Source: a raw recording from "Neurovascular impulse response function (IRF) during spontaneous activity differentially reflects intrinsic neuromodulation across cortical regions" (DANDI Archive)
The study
The authors use widefield imaging of dorsal cortex in awake, head-fixed mice to relate spontaneous neuronal activity, neuromodulator release and haemoglobin changes, with pupil size, whisking and body movement as arousal measures.

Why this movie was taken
It is one of many resting-state recordings, not chosen for what it shows, and may be uneventful. Female Thy1-jRGECO1a mouse with EEG electrodes, no stimulus, windows over both hemispheres, anterior up (possibly rotated or mirrored). Left: neuronal calcium (jRGECO1a), -5.4 to +7.2% dF/F. Middle: norepinephrine (GRAB-NE), -3.0 to +3.6% dF/F. Right: total haemoglobin (blood volume), -2.0 to +2.0 uM. Black to white in each; same field, brighter is more, relative to each pixel's clip median, so constant differences are removed. Black surround is masked out. 54 s excerpt, 181 frames, 0.3 s apart; in the middle and right panels every second frame is interpolated. Single cells are not resolved. Fluorescence is corrected for haemoglobin absorption, but vessel artefacts can remain; motion and bleaching are uncorrected. Spatial scale not recorded. Pupil diameter (2 s means) has local peaks at 4-6, 20-22 and 46-48 s; body movement is highest at 24-26 s.

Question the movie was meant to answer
How do calcium, norepinephrine and blood volume vary over space and time at rest, and does the relation between calcium and blood volume depend on neuromodulation?

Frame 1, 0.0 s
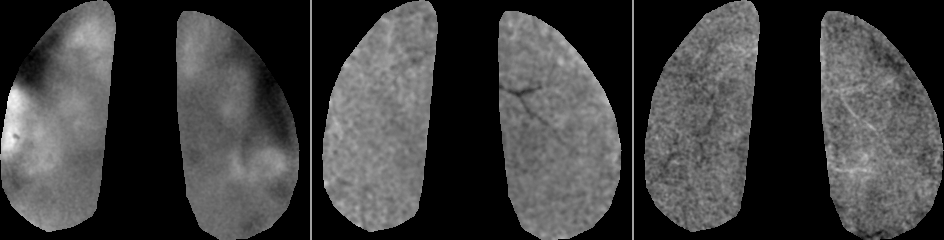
Three coupled systems share this awake mouse's dorsal cortex. Excitatory, mainly pyramidal, neurons carry jRGECO1a, which brightens as spiking and synaptic input raise their calcium; each pixel pools many cell bodies and their neuropil. GRAB-NE reports norepinephrine, released across cortex chiefly by locus coeruleus axons, whose activity in other work rises just before the pupil dilates (PMC5105162). Total haemoglobin tracks blood volume: active neurons and astrocytes normally relax arterioles within a second or two, whereas norepinephrine can constrict them, though it can also raise flow (PMC12516802). The recording asks how these signals vary together at rest, and whether norepinephrine changes how calcium maps onto blood volume.

At the start, neuronal activity is strongly regional while the other two systems sit near baseline. One hemisphere has high calcium along its lateral edge, probably lateral somatosensory cortex, directly behind an anterolateral territory well below its own median. The opposite hemisphere has a similar anterolateral low but only a weaker posterolateral patch, so the pattern is partly bilateral. Norepinephrine is close to its median almost everywhere, which argues against a strong arousal surge now; the dark branching vessel there is probably residual haemoglobin absorption, since bright vessels run through the same hemisphere's blood-volume map. Blood volume shows no patch matching the active strip, perhaps because dilation lags, though one frame cannot establish timing.

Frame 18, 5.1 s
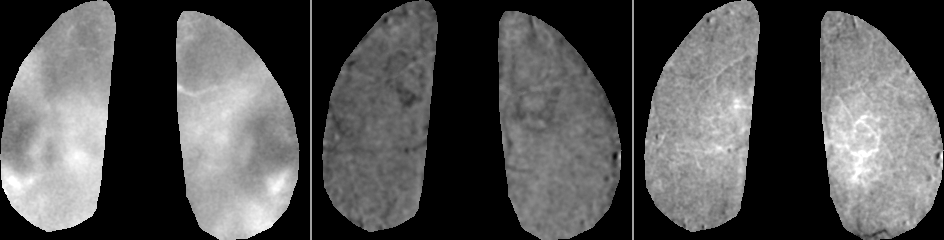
Cortical activity switches from brief lateral bursts to a bilateral wave, and blood volume begins to follow. For the first 2.4 s, calcium patches along the lateral edges come and go within about a second, not always matched across the hemispheres, then fade to a quiet moment at 3.3 s. By 4.2 s, ring-shaped patches appear in medial parietal cortex of both hemispheres; by 5.1 s calcium is high over most dorsal cortex, strongest medially and posterolaterally. Callosal or shared thalamic drive probably synchronises the two sides.

Within a second of the medial rise, blood volume increases there along branching vessels, consistent with arteriolar dilation, though more strongly in one hemisphere. An earlier swell at 1.2 s is broader, more like a hemisphere-wide change than a response to the lateral bursts, which gain no clear matching patch.

GRAB-NE swings up and down by about 1% without a net trend: it is low at 1.2 s, as blood volume swells, recovers by 2.4 s, is low again at 4.2 s and rebounds briefly at 4.8 s. Such rapid reversals, with vessels darkening and brightening, suggest haemoglobin absorption or motion more than a true norepinephrine dip.

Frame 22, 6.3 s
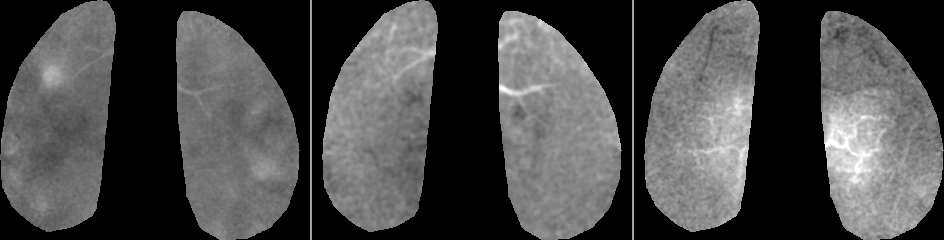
The bilateral wave of neuronal activity ends while its vascular response outlasts it, a direct view of the lag between neurons and blood vessels. Calcium falls within about 0.6 s over medial cortex and last in posterolateral cortex, as synchronous firing stops and cells clear calcium. At 6.0 s smaller lateral patches appear in both hemispheres; one anterolateral focus still stands out at 6.3 s, without an equal partner opposite.

Medial parietal blood volume keeps growing to about 5.7-6.0 s, filling branching vessels and tissue between them, then begins to recede. It remains stronger in one hemisphere. Frontal blood volume drops bilaterally, perhaps because frontal neurons joined the wave weakly, or through constriction.

GRAB-NE reaches its low at 5.4 s, then rises diffusely by 6.3 s. Release near the pupil peak could contribute, but the abrupt dip and vessels flipping from dark to bright suggest haemoglobin or motion artefact, weakening the earlier idea of a true norepinephrine dip.

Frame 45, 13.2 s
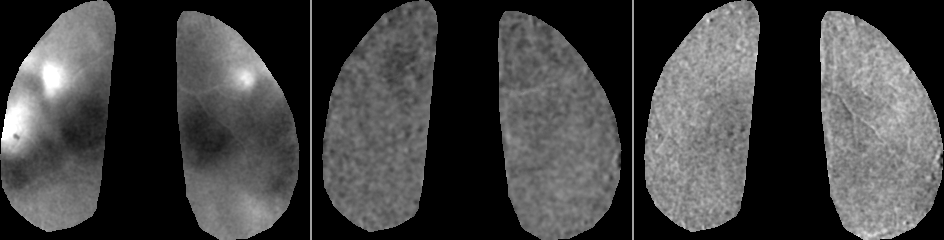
Neuronal activity moves from a widespread pause into changing lateral patterns, while GRAB-NE makes a brief rise and fall. At 7.5 s, calcium is low over frontal and lateral cortex of both hemispheres, perhaps because neurons share a silent, hyperpolarised phase. One lateral edge fires from 9.0 s and its partner joins at 9.6 s. At 11.4-11.7 s anterolateral neurons burst on both sides, the strongest bilateral activity of this interval, and from 12.6 s compact mirrored anterolateral foci fire, suggesting a callosally linked sensorimotor domain. By 13.2 s one lateral edge fires strongly while medial parietal calcium falls bilaterally.

The medial vascular response is largely gone by 7.5 s. Blood volume dips, most clearly frontally, at 9.0-9.6 s, then swells broadly by 12.6 s, most over the cortex that had burst about a second earlier. Local dilation probably adds to a wider recovery.

GRAB-NE peaks on both sides at 6.6 s (about 1%, most frontally), shortly after the pupil peak, reverses by 8.4 s and drifts slightly down after 9.6 s. Release could contribute to the peak, but frontal blood volume is falling then, so haemoglobin residue remains possible. The later bursts occur without a norepinephrine surge.

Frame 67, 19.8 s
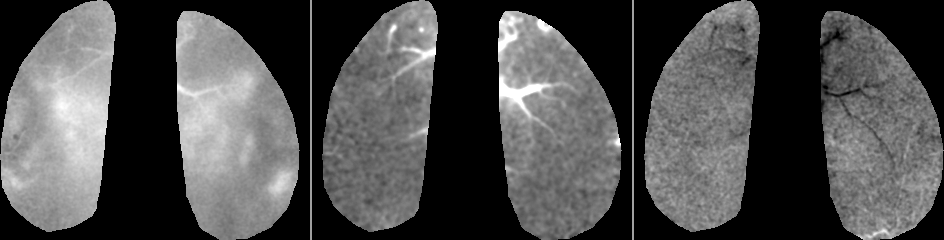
Cortical neurons swing from lateral firing into a bilateral pause, then build a medial wave again. The lateral strip that fired at 13.2 s is among the quietest cortex at 14.4 s, as is its opposite counterpart, suggesting a shared down-state. Lateral patches return bilaterally at 16.2-16.5 s, ring-shaped medial parietal patches at 17.7 s, and by 19.8 s calcium is raised broadly, most strongly medially.

Vessels follow neurons in both directions. Medial parietal blood volume drops on both sides at 13.8 s, in the territory where calcium had just fallen, and recovers by 14.4-15 s. It then rises along parietal vessels by 18.6 s, about a second after the rings, and holds to 19.2 s. The strong 13.2 s lateral burst leaves only a faint trace, so the gain of coupling differs between regions.

By 19.8 s blood volume is falling everywhere, parietal cortex back to baseline and frontal midline vessels well below it; those vessels flare in GRAB-NE and faintly in calcium. That opposite change points to haemoglobin or motion artefact. Between vessels, GRAB-NE only recovers from its 18.6 s dip, so norepinephrine-driven constriction near the approaching pupil peak remains possible but unproven.

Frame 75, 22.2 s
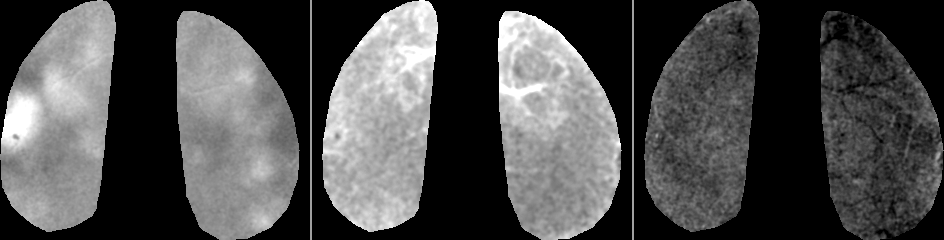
The cortex leaves the bilateral medial wave for a state in which GRAB-NE is high while blood volume falls. A central focus flares in one hemisphere at 20.1 s, medial parietal and posterolateral neurons reach their strongest firing on both sides at 20.4 s, and activity fades by 21.9 s to a uniform level still above median. Within 0.3 s the recurring lateral strip in one hemisphere bursts without an equal partner opposite, so this domain can be recruited locally.

Parietal blood volume recovers from baseline at 19.8 s to about 0.4 uM at 20.4-21.0 s on both sides while frontal cortex stays below its median, so a lagged dilation seems to sit on a wider fall. Both hemispheres then lose about 0.75 uM between 21.6 and 22.2 s.

GRAB-NE climbs first, to about 1.5% by 20.4 s while blood volume holds steady, and to 1.8% by 22.2 s, including tissue between vessels, near the pupil peak. That order fits release, probably from locus coeruleus axons, followed by constriction. However, in another mouse a GRAB sensor designed not to respond to norepinephrine also brightens by 1-2% with pupil dilation, so this rise alone does not prove release.

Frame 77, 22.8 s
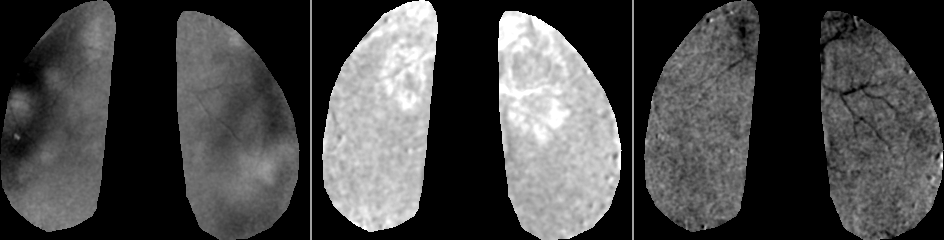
Cortical neurons shut the local burst down within 0.6 s while GRAB-NE keeps rising. The lateral strip shrinks to a weak remnant, and calcium around it falls well below its median. Lateral cortex opposite also dims, though it had no equal burst, so this looks like a shared withdrawal of drive or a down-state rather than only local inhibition after firing. A posterolateral patch in that hemisphere persists.

GRAB-NE brightens through most of both hemispheres, to about 2%. The brightest islands lie in frontomedial tissue between vessels, but the same tissue darkened most in the dips near 1.2 and 15.6 s, so these islands probably mark stronger sensor expression and not sites of extra release. The biological event, if real, is cortex-wide, as expected for diffuse locus coeruleus output. Tissue blood volume meanwhile recovers slightly, so the two signals do not simply mirror each other, which favours some real release as arousal builds.

Branching vessels darken further against that recovering tissue, most clearly in one hemisphere. Norepinephrine could be constricting surface arteries, but vessel type is unresolved and motion could sharpen their edges.

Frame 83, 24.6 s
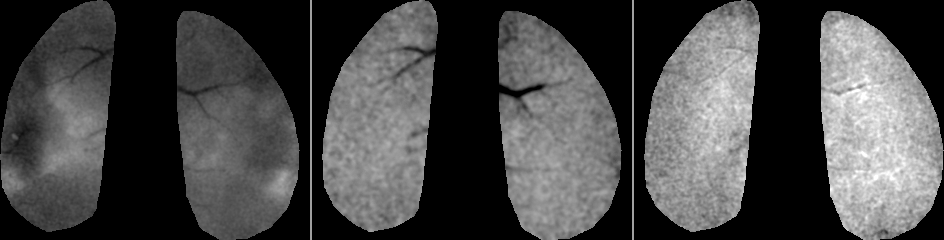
Neurons run through another lateral burst and pause, then norepinephrine and blood volume reverse together as the period of greatest body movement begins. The posterolateral patch that survived at 22.8 s grows into strong firing along that hemisphere's lateral cortex by 23.4 s, without an equal partner opposite. Anterolateral calcium then falls on both sides by 23.7 s, again suggesting a shared down-state. By 24.6 s small posterolateral foci are active bilaterally, and medial calcium rises mainly in the hemisphere that did not burst.

Medial parietal vessels lose blood volume around 23.4 s, perhaps an undershoot where they had filled earlier. After 24.0 s blood volume rises across both hemispheres within about 0.6 s, too broadly to follow the lateral burst. Released constriction or a movement-related pressure change could contribute.

GRAB-NE holds its frontomedial pattern to 24.0 s, then drops just as fast, and its vessels turn dark. This abrupt mirrored reversal weakens my 22.8 s case for real release, favouring haemoglobin or motion contamination, though some norepinephrine may have been cleared.

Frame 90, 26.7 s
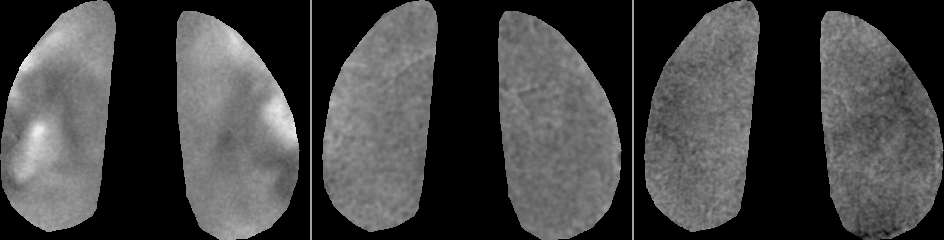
Cortical neurons run a third medial wave, then fire strongly in lateral cortex while blood volume falls during the period of greatest body movement. Ring-shaped parietal calcium patches peak bilaterally at 24.9 s and fade within a second. An arc then rises in one lateral cortex, anterolateral calcium dips on both sides, and by 26.7 s neurons fire in different lateral and posterolateral domains of the two hemispheres and along both frontolateral margins. Movement-related sensory or motor drive probably contributes.

Blood volume was already high before the rings, so the wave did not start this rise. It drains first from lateral cortex, near baseline by 25.8 s, while medial parietal cortex on both sides stays about 0.8 uM above its median until then. That lingering matches where the rings fired and is probably their lagged dilation, riding on a global fall. Blood volume is low everywhere by 26.7 s.

GRAB-NE dips at 25.2 s, recovers by 25.8 s, and does not rise as blood volume falls. Simple mirroring thus cannot explain both signals, a caveat to my 24.6 s reading. Vessel edges sharpening at 26.1–26.4 s suggest brain motion, so the norepinephrine level remains uncertain.

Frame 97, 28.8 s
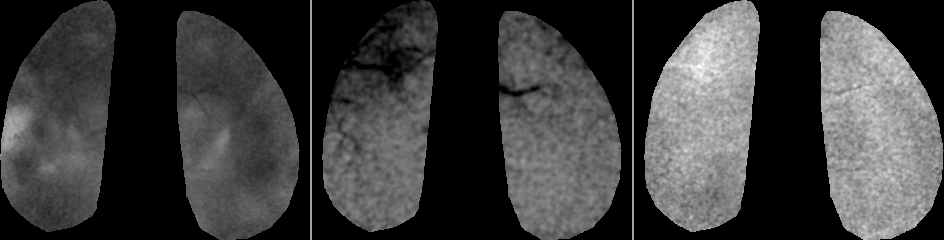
Cortical neurons pass from a sequence of lateral and frontal bursts into widespread quiet, while blood volume reverses from its low to a broad high. Firing moves to both frontolateral margins at 27.0 s, then to an anterolateral focus strongest in one hemisphere at 27.3-27.9 s, as lateral cortex opposite falls silent. Roughly mirrored lateral patches fire at 28.2 s. By 28.8 s calcium is low, especially frontally, apart from one lateral patch and small parietal foci.

Blood volume bottoms at 27.0 s and climbs bilaterally from then on, first and most around the anterolateral focus, which reaches about twice the rise of surrounding cortex by 28.8 s. This fits local arteriolar dilation on top of a global rise, perhaps movement-related or released constriction.

GRAB-NE brightens to about 1.3% over both hemispheres at 27.6 s, without matching calcium. The medial islands that stand out are the ones seen at 22.8 s, so they reflect a fixed local sensitivity and give no evidence of local release. The signal is back near its median by 28.2 s, which is abrupt for norepinephrine clearance. The later frontal darkening is stronger in the hemisphere whose anterolateral cortex filled with blood, favouring residual haemoglobin absorption.

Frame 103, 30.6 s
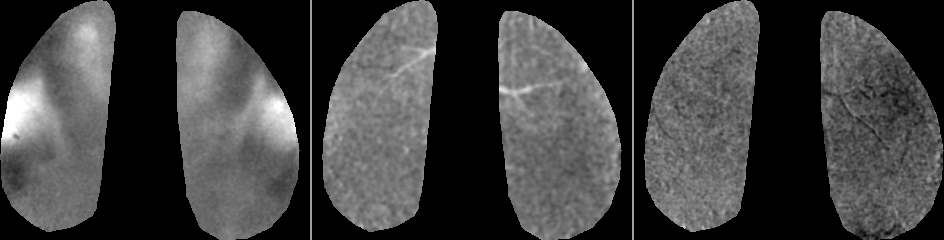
Cortical neurons separate into opposing domains on both sides: anterolateral neurons fall silent while lateral, probably somatosensory, neurons fire strongly. A lateral burst at 29.1 s, stronger in one hemisphere, collapses within 0.3 s. Anterolateral calcium then sinks bilaterally, deepest at 30.3 s, as lateral firing returns in one hemisphere and then its counterpart. Frontomedial neurons also become active bilaterally. Callosal or shared thalamic drive could synchronise the sides, while inhibition or withdrawn input quiets neighbouring areas.

Small parietal vessels gain blood volume at 29.1–29.4 s, shortly after the foci at 28.8 s, consistent with local dilation. Blood volume then falls across both hemispheres, lowest by 30.6 s over one silent anterolateral area. Reduced drive may contribute, but the opposite silent area empties less. The lateral bursts have no clear vascular response yet.

GRAB-NE bottoms near 29.4 s and recovers as blood volume falls. Release with constriction is possible, but this mirroring without visible lag, bright vessels and paired light-dark vessel edges at 30.0 s favour haemoglobin residue and brain motion.

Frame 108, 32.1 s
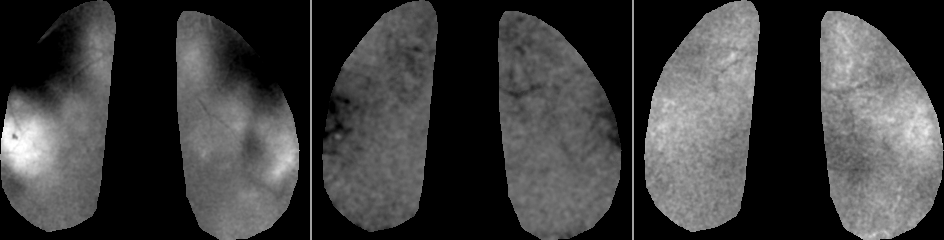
Lateral neurons sustain firing in both hemispheres, and this time blood volume probably follows. In one hemisphere the burst sweeps into anterolateral cortex at 30.9 s, with only a narrow strip active opposite. It collapses by 31.2 s, and anterolateral calcium sinks bilaterally to a deep low by 32.1 s, while neurons just behind keep firing. GRAB-NE and blood volume show no matching patch there, so this low is probably neuronal silence, through a local down-state or inhibition.

Blood volume rises first over lateral cortex at 31.2–31.5 s, about a second after firing strengthened there, then frontomedially after neurons there had been active. Medial parietal cortex fills last in one hemisphere. This regional order supports lagged dilation on top of a global refilling. Earlier brief lateral bursts left little trace, so longer firing may matter.

GRAB-NE falls and its vessels turn from bright to dark, including along both filling lateral edges, which favours haemoglobin residue, although reduced norepinephrine could also be releasing constriction.

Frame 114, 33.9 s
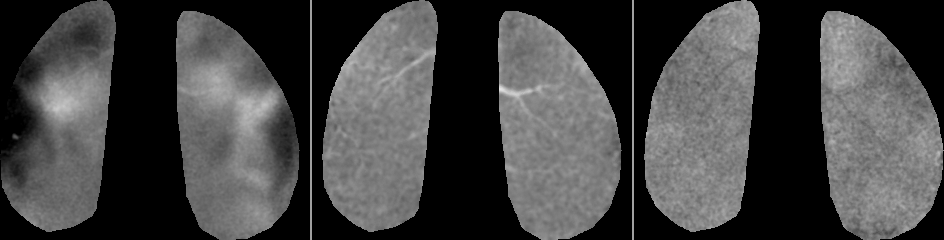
Cortical neurons switch from lateral firing to a brief medial event, then to paired focal bursts, while blood volume outlasts the lateral activity before draining. By 32.4 s both lateral bursts have collapsed, the anterolateral low has lifted, and frontomedial and medial parietal neurons are active bilaterally; by 32.7 s they too are quiet. At 33.0 s compact, roughly mirrored anterolateral foci fire, supporting a callosally or thalamically linked domain. By 33.9 s broader central patches follow as calcium at both lateral edges falls deeply, probably through withdrawn drive or inhibition.

Blood volume stays high to 33.0 s, and the late-filling parietal area catches up. This began too soon to credit to the medial event alone. Blood volume then falls broadly within about 0.6 s, lingering frontally in one hemisphere; the foci have no clear vascular response yet.

GRAB-NE rises as blood volume falls, and the same midline vessels turn bright in GRAB-NE and calcium but dark in blood volume. This again favours haemoglobin residue, although norepinephrine-driven constriction remains possible.

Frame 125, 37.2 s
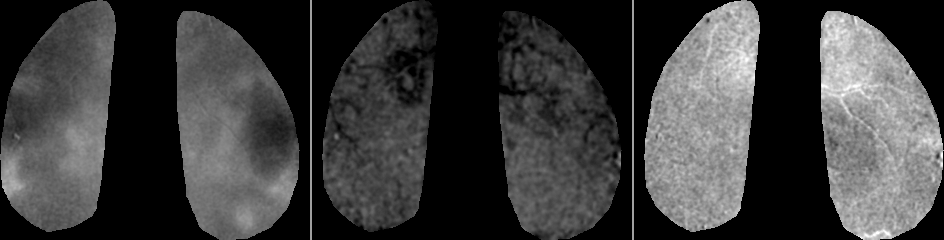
Cortical neurons alternate between lateral bursts and pauses while blood volume swings from a regional low to a widespread high. By 34.5 s, the anterolateral territory that fired at 33.9 s in one hemisphere falls deeply silent, while lateral foci persist opposite. Lateral firing returns on both sides at 35.1 s, wanes by 36.0 s, rebounds at 36.6 s and fades by 37.2 s, suggesting repeated, loosely synchronised recruitment and withdrawal of drive.

Medial parietal blood volume sinks in one hemisphere, and more weakly opposite by 36.0 s. Calcium there shows no matching low, so an undershoot after the late filling is plausible. Blood volume then rises broadly, most frontally, too widely to follow the lateral bursts; the parietal low persists on one side.

GRAB-NE falls deeply after 36.0 s, and its vessels darken as they brighten in blood volume, again implicating haemoglobin residue. However, it also falls over the still-emptied parietal area, so simple local mirroring is insufficient. Reduced norepinephrine may be releasing constriction, though motion remains possible.

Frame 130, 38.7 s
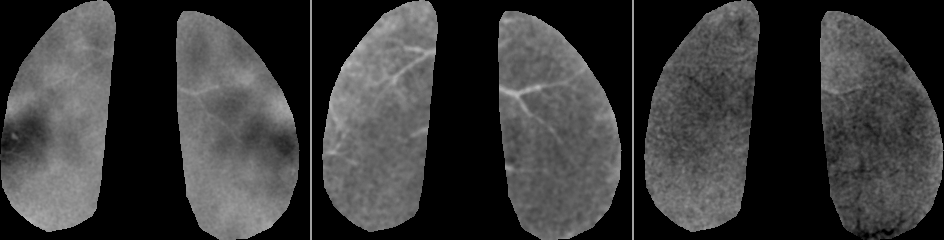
Anterolateral neurons fire together in both hemispheres and then stop, as blood volume leaves its broad high. Weak medial parietal calcium patches at 37.5 s give way by 38.1 s to compact, mirrored anterolateral foci. These expand into strong frontolateral firing at 38.4 s and collapse by 38.7 s, while lateral cortex just behind falls deeply silent on both sides. The same order, foci then lateral silence, appeared at 33.0–33.9 s, strengthening the case for a linked bilateral domain that fires as its neighbours lose drive or are inhibited.

The emptied parietal area partly refills by 37.8 s, supporting recovery from an undershoot. Blood volume then falls by about 0.9 uM across both hemispheres within 0.6 s while the foci fire, so this is not their lagged response, which has not appeared yet.

GRAB-NE sinks to its lowest level so far at 37.8 s, about -1.9%, while the pupil stays small, then rises as blood volume falls, and its vessels flip from dark to bright, some also in calcium. Low norepinephrine with full vessels fits relaxed constriction at low arousal, but the abrupt mirrored reversal again favours haemoglobin residue, and no pupil peak is reported here to support release.

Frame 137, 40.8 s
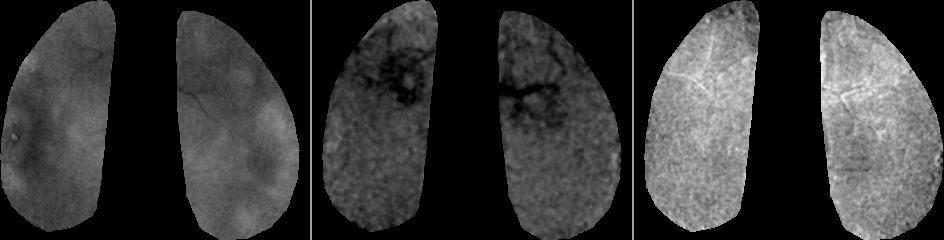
Anterolateral neurons fire in repeated bilateral bursts separated by silence, and blood volume then rebounds across both hemispheres. Mirrored foci return at 39.0 s, anterolateral calcium falls deeply at 39.3 s, and firing resumes by 39.6 s. By 40.2 s neurons fire in more central domains as both lateral edges go quiet; these fade by 40.8 s. The roughly 0.6 s repetition suggests alternating active and down-states across a linked bilateral network, but sampling every 0.3 s could alias a faster rhythm.

Blood volume bottoms near 39.0 s. By 40.2 s one hemisphere refills earlier frontolaterally than in medial parietal cortex, so the foci may be gaining their lagged response. The widespread high by 40.8 s is too broad for them alone.

GRAB-NE stays raised until 40.2 s as blood volume starts recovering, then drops within 0.6 s, most around the frontomedial vessels. Falling norepinephrine may release constriction, but the dark vessels and abrupt reversal favour haemoglobin residue.

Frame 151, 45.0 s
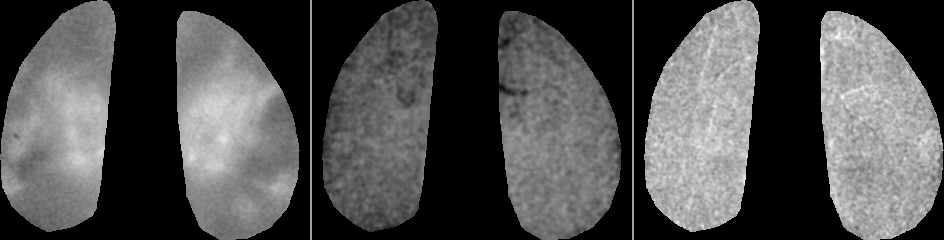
Neurons pass from paired lateral bursts through a near-silent phase into another bilateral medial wave, the strongest activity of this interval. Lateral cortex fires on both sides at 41.4–42.3 s and collapses by 42.9 s except for one focus. Faint anterolateral and lateral patches return at 43.5 s, and both lateral edges fire again at 44.1 s. By 45.0 s medial parietal and central neurons fire together while part of lateral cortex stays quiet, probably through shared callosal or thalamic drive.

Blood volume drains by 42.3 s and sinks deepest over medial parietal cortex of one hemisphere, at 43.8 s, where calcium was also modest. Lateral cortex of that hemisphere keeps its blood through this fall, about a second after its sustained firing, so local dilation there, withdrawn parietal drive or an undershoot could all shape the pattern. The parietal area refills by 44.4–45.0 s, beginning before the wave is strong, so the wave did not start this rise.

GRAB-NE recovers frontally by 42.3 s, then declines again. It shows no matching rise over the emptied parietal area, arguing against local norepinephrine-driven constriction there. Its frontal vessels still darken as blood returns, consistent with haemoglobin residue, and paired vessel edges indicate motion.

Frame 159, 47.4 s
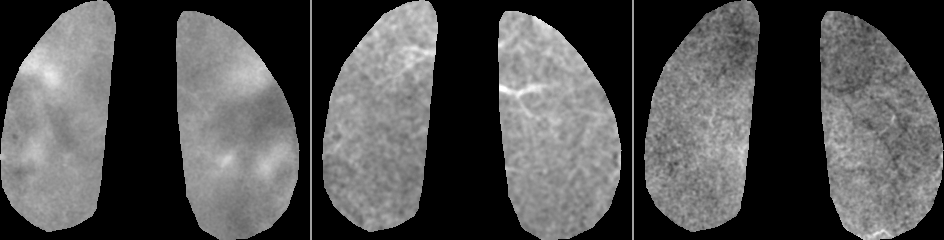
The bilateral medial wave peaks twice and ends, and parietal vessels respond with a clear lagged filling. Medial and central neurons fire most strongly at 45.3–45.6 s, when posterolateral cortex joins them, and again at 46.8 s. Calcium then falls within about 0.3 s, and by 47.1 s most cortex is near quiet except one medial parietal focus. At 47.4 s anterolateral foci return, stronger in one hemisphere, with lateral cortex silent opposite.

Branching parietal vessels fill bilaterally after 45.6 s, peak near 1.4 uM at 46.2 s and recede by 47.4 s, although firing continues to 46.8 s. Frontal blood volume falls below its median, sparing medial parietal cortex longer. A broad fall may therefore be cutting the local dilation short.

GRAB-NE rises diffusely after 46.2 s, including between vessels. Medial wave, parietal filling, frontal emptying and GRAB-NE rise also accompanied the two earlier pupil peaks, so they probably belong to one arousal-linked sequence, perhaps with norepinephrine-driven constriction. Pupil timing is not proof, because a norepinephrine-insensitive GRAB sensor in another mouse follows the pupil too and its vessels flare in the same way. The frontal vessel flares here are therefore probably haemoglobin residue or motion.

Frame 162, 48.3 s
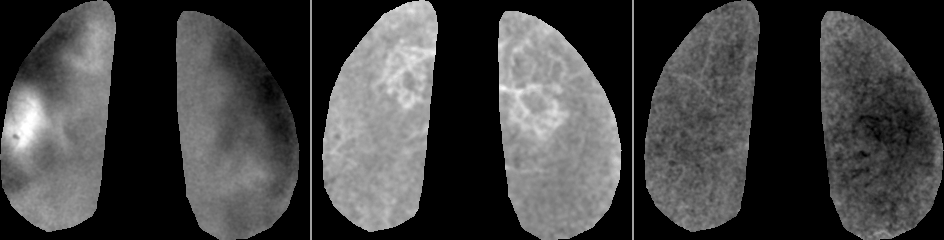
Lateral neurons fire strongly in one hemisphere out of a shared pause, while GRAB-NE peaks and blood volume falls. The anterolateral foci collapse by 47.7 s, and anterolateral and lateral calcium sinks on both sides by 48.0 s, consistent with a bilateral down-state. By 48.3 s one lateral strip bursts, with weaker frontomedial activity, but lateral cortex opposite stays silent. As at 22.2 s, this domain can escape the pause locally, perhaps through one-sided sensory drive.

GRAB-NE reaches about 1.4% at 48.0 s, much the same in both hemispheres and near the pupil peak, as a cortex-wide release would look. Its frontomedial islands and vessel loops are the recurring pattern of this window, so they do not locate release, and haemoglobin residue or motion still contributes.

Blood volume falls in both hemispheres, deepest along vessels and tissue of lateral and parietal cortex in the hemisphere that stays silent. Because GRAB-NE rises about equally on both sides, neither norepinephrine alone nor simple mirroring explains this regional drop. Reduced neuronal drive could contribute, but the silence is recent; the burst is too new for its lagged response.

